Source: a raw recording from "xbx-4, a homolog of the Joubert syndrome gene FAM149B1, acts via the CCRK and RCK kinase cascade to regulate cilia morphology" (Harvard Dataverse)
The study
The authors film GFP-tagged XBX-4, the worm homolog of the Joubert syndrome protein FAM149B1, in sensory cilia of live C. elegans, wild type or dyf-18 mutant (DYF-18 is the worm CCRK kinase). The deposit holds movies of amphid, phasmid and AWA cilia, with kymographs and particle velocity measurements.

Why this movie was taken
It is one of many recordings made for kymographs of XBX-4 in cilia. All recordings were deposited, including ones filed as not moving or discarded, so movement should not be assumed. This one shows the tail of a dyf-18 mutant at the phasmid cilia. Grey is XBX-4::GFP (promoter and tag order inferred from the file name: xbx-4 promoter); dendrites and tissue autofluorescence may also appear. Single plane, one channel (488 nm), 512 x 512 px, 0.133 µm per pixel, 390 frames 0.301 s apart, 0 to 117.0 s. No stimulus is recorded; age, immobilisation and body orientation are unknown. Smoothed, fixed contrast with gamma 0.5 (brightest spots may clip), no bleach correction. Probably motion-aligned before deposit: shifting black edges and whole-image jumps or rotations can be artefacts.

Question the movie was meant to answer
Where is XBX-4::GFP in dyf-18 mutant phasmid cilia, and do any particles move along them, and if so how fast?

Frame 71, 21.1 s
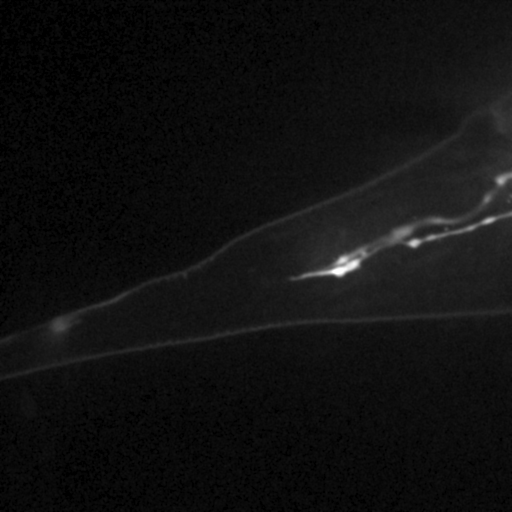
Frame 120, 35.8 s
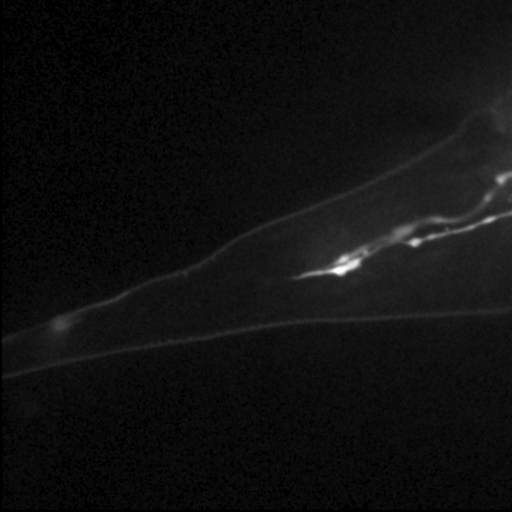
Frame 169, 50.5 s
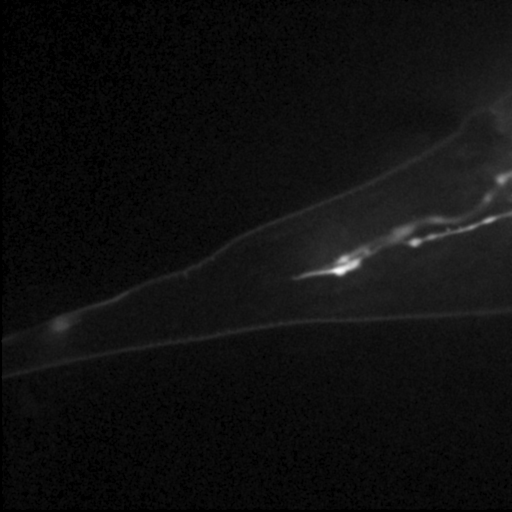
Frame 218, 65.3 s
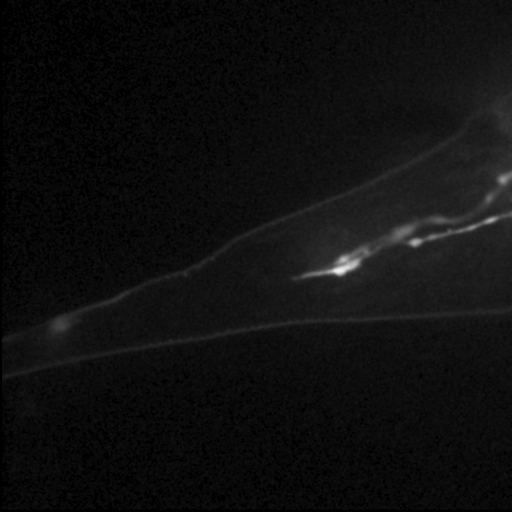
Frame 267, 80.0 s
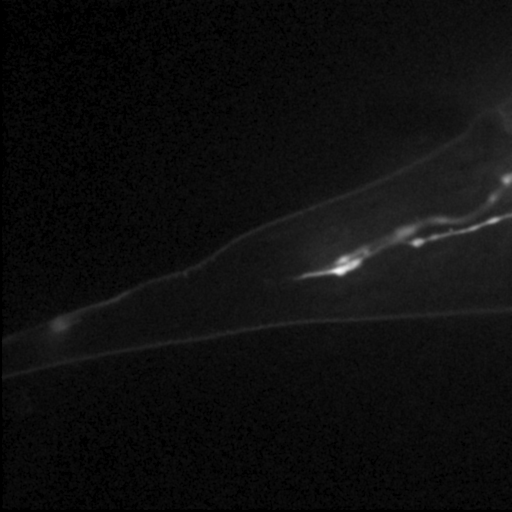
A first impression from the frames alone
XBX-4 enters the dyf-18 mutant cilia in slow tipward particles. Seen, as measured in the notes: the clearest tracks (about 20-27, 34-41, 50-57, 94.5-104 and 110.5-116 s) leave the accumulations and run tipward at about 0.3 to 0.45 µm/s. Established: wild-type worm anterograde IFT runs at about 0.75 µm/s in the middle segment and 1.2 µm/s in the distal segment. Inference: without DYF-18, XBX-4 may ride slowed trains, meet altered microtubules, or hop on and off trains. The deposit movies already compared point the same way but cover few animals.

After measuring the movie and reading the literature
XBX-4 crawls slowly in dyf-18 mutant cilia
In all four recordings of worms lacking the kinase DYF-18, the ciliary protein XBX-4 moves toward the cilium tip at roughly 0.13 to 0.4 µm per second, slower than published normal ciliary transport, and this slow signal is missing from the main cilium in both normal recordings examined.

First, what is missing. No motor or IFT marker was imaged, imaging conditions and animal identities are unrecorded, only two wild types could be opened, and the source paper was unavailable. Cause and genotype effect are therefore inferred.

What is seen is solid. In this dyf-18 phasmid cilium, five of five named tracks run tipward at 0.29 to 0.41 µm/s. Tests that do not choose tracks give about 0.25 µm/s, one-way. The motion persists in three of three jump-free stretches and without drift correction, and is lacking on the cuticle and beside the cilium. Alignment, averaging along the line, and detrending therefore do not explain it.

It repeats in three of three other dyf-18 recordings, with peaks from 0.13 to 0.24 µm/s, so four of four. All 16 dyf-18 quarters carry slow tipward signal of at least 0.076; all eight wild-type quarters on the main cilium stay at or below 0.05. Synthetic slow particles of matching relative brightness were recovered in both wild types. Some results are less tidy. Movie 154 fails the two-point test at the longest separation, movie 155 has a few reverse lines, and wild types have two or three slow lines each. Four recordings against two cannot reach conventional significance.

Wild-type speed remains open. One of two wild types peaks near 1.05 µm/s, weakly. Its consistent sign over time is not specific, because dyf-18 movies show the same in the fast band. The contrast that holds is therefore presence against absence of slow motion, not slow against a measured wild-type speed.

Published worm IFT cargo moves at about 0.74 to 1.2 µm/s (PMC2268012). DYF-18 acts upstream of DYF-5 (PMC9391949), and a cited title states that DYF-5 mutation reduces kinesin-2 speeds. Slowed IFT carrying XBX-4 is the best explanation, about 55%; hopping between trains and altered microtubules are live rivals. Slow kinesin-II movement near the base is known in wild-type phasmids (PMC11043347), but these tracks run further.

The authors quantified velocities in both genotypes. What may be new is the slow XBX-4 motion without DYF-18, unless their paper reports it. I score this as a sound new case of a known kind. Imaging XBX-4 with an IFT subunit and each kinesin-2, counted by animal, would decide the cause.

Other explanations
(1) XBX-4 hops on and off normal-speed trains. For: kinesin-II switching lowers apparent speed in wild-type phasmids (PMC11043347). Against: clumps keep a slope over 2-3 µm. About 15%.
(2) Altered axonemal microtubules slow otherwise normal motors. For: the cascade affects microtubule stability. Untested here; about 15%.
(3) Transition-zone movement. For: kinesin-II moves at about 0.1-0.35 µm/s across the first micrometre. Against: tracks run beyond that distance from the bright accumulation, though the base is unmarked. About 5%.
(4) Foreshortening. A true 0.75-1.2 µm/s needs cosine about 0.3 and cilia near 17 µm; visible lengths are 4.5-5.5 µm in dyf-18, 6.5-6.9 in wild type. dyf-18 loss elongates cilia, so the shorter visible length leaves room for some tilt or for unfilled tips. Under 5% as sole cause.
(5) Drift, jumps, bleaching or focus. Against: jump-free stretches and uncorrected drift give the same peaks. About 2%.
(6) Overexpression aggregates, anaesthetic, temperature or poor health. Unrecorded; about 10%.

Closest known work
Nearest opened: PMC11043347 (passages). Same: phasmid cilia, slow apparent kinesin-II movement near the base. Differs: wild type, single molecules, no XBX-4 or DYF-18.
PMC9391949 (opened): DYF-18/DYF-5/CDKL-1 pathway and cilium shape; no XBX-4 speeds.
PMC2268012 (passages): DYF-11::GFP 0.74 and 1.15 µm/s in amphid middle and distal segments, and 1.21 µm/s in bbs-7 mutant phasmid cilia; the normal-speed reference, not matched imaging.
PMC12158429 (passages): names DYF-5 and DYF-18 as length regulators and cites Burghoorn 2007, whose title reports reduced kinesin-2 speed in DYF-5 mutants. That paper was tried as PMC1855366 and not available. Same pathway and direction; differs in kinase and cargo.
PMC8692433 (source): tried, not available.
PMC3555793 (opened): MOK knockdown raises anterograde speed in mouse cells, the opposite direction.
PMC13126320 (opened) and PMC11217292 (passages): no XBX-4 transport in the parts read.
Left as new, unless the source paper reports it: slow XBX-4 motion without DYF-18.

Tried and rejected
Measurements against or not supporting the reading:
- Movie 154, two-point test: agrees at 0.8 and 1.2 µm but at 1.6 µm picks the reverse lag (r = 0.182 against 0.125), even with wide lags.
- Movies 154 and 155 at 1.2 µm: reversed-lag correlations of 0.127 and 0.121, close to the forward 0.182 and 0.156.
- Reverse slow lines: 3 in 155, against 5 tipward; wild types gave 2 (222) and 3 (228) tipward lines with medians near 0.2 µm/s, so slow wild-type events are not strictly zero. dyf-18 gave 5-14.
- Long-line detection gave similar tipward and reverse counts in several movies (9/9 in 154, 11/11 in 155) and, for wild type, medians at noise-prone fast speeds; rejected for medians.
- Shuffle-normalised detection is biased to slow lines; rejected for speed distributions.
- Wild type 222 has no consistent speed (peaks 0.1 to 0.79 depending on detrending).
- A second process in each wild type showed no directional motion (asymmetry at most 0.010), but it is dim and its identity as cilium or dendrite is unknown, so it counts neither way.
The reader's 'enters the cilia' was not tested: entry across the base is hidden by the bright, partly clipped accumulation.

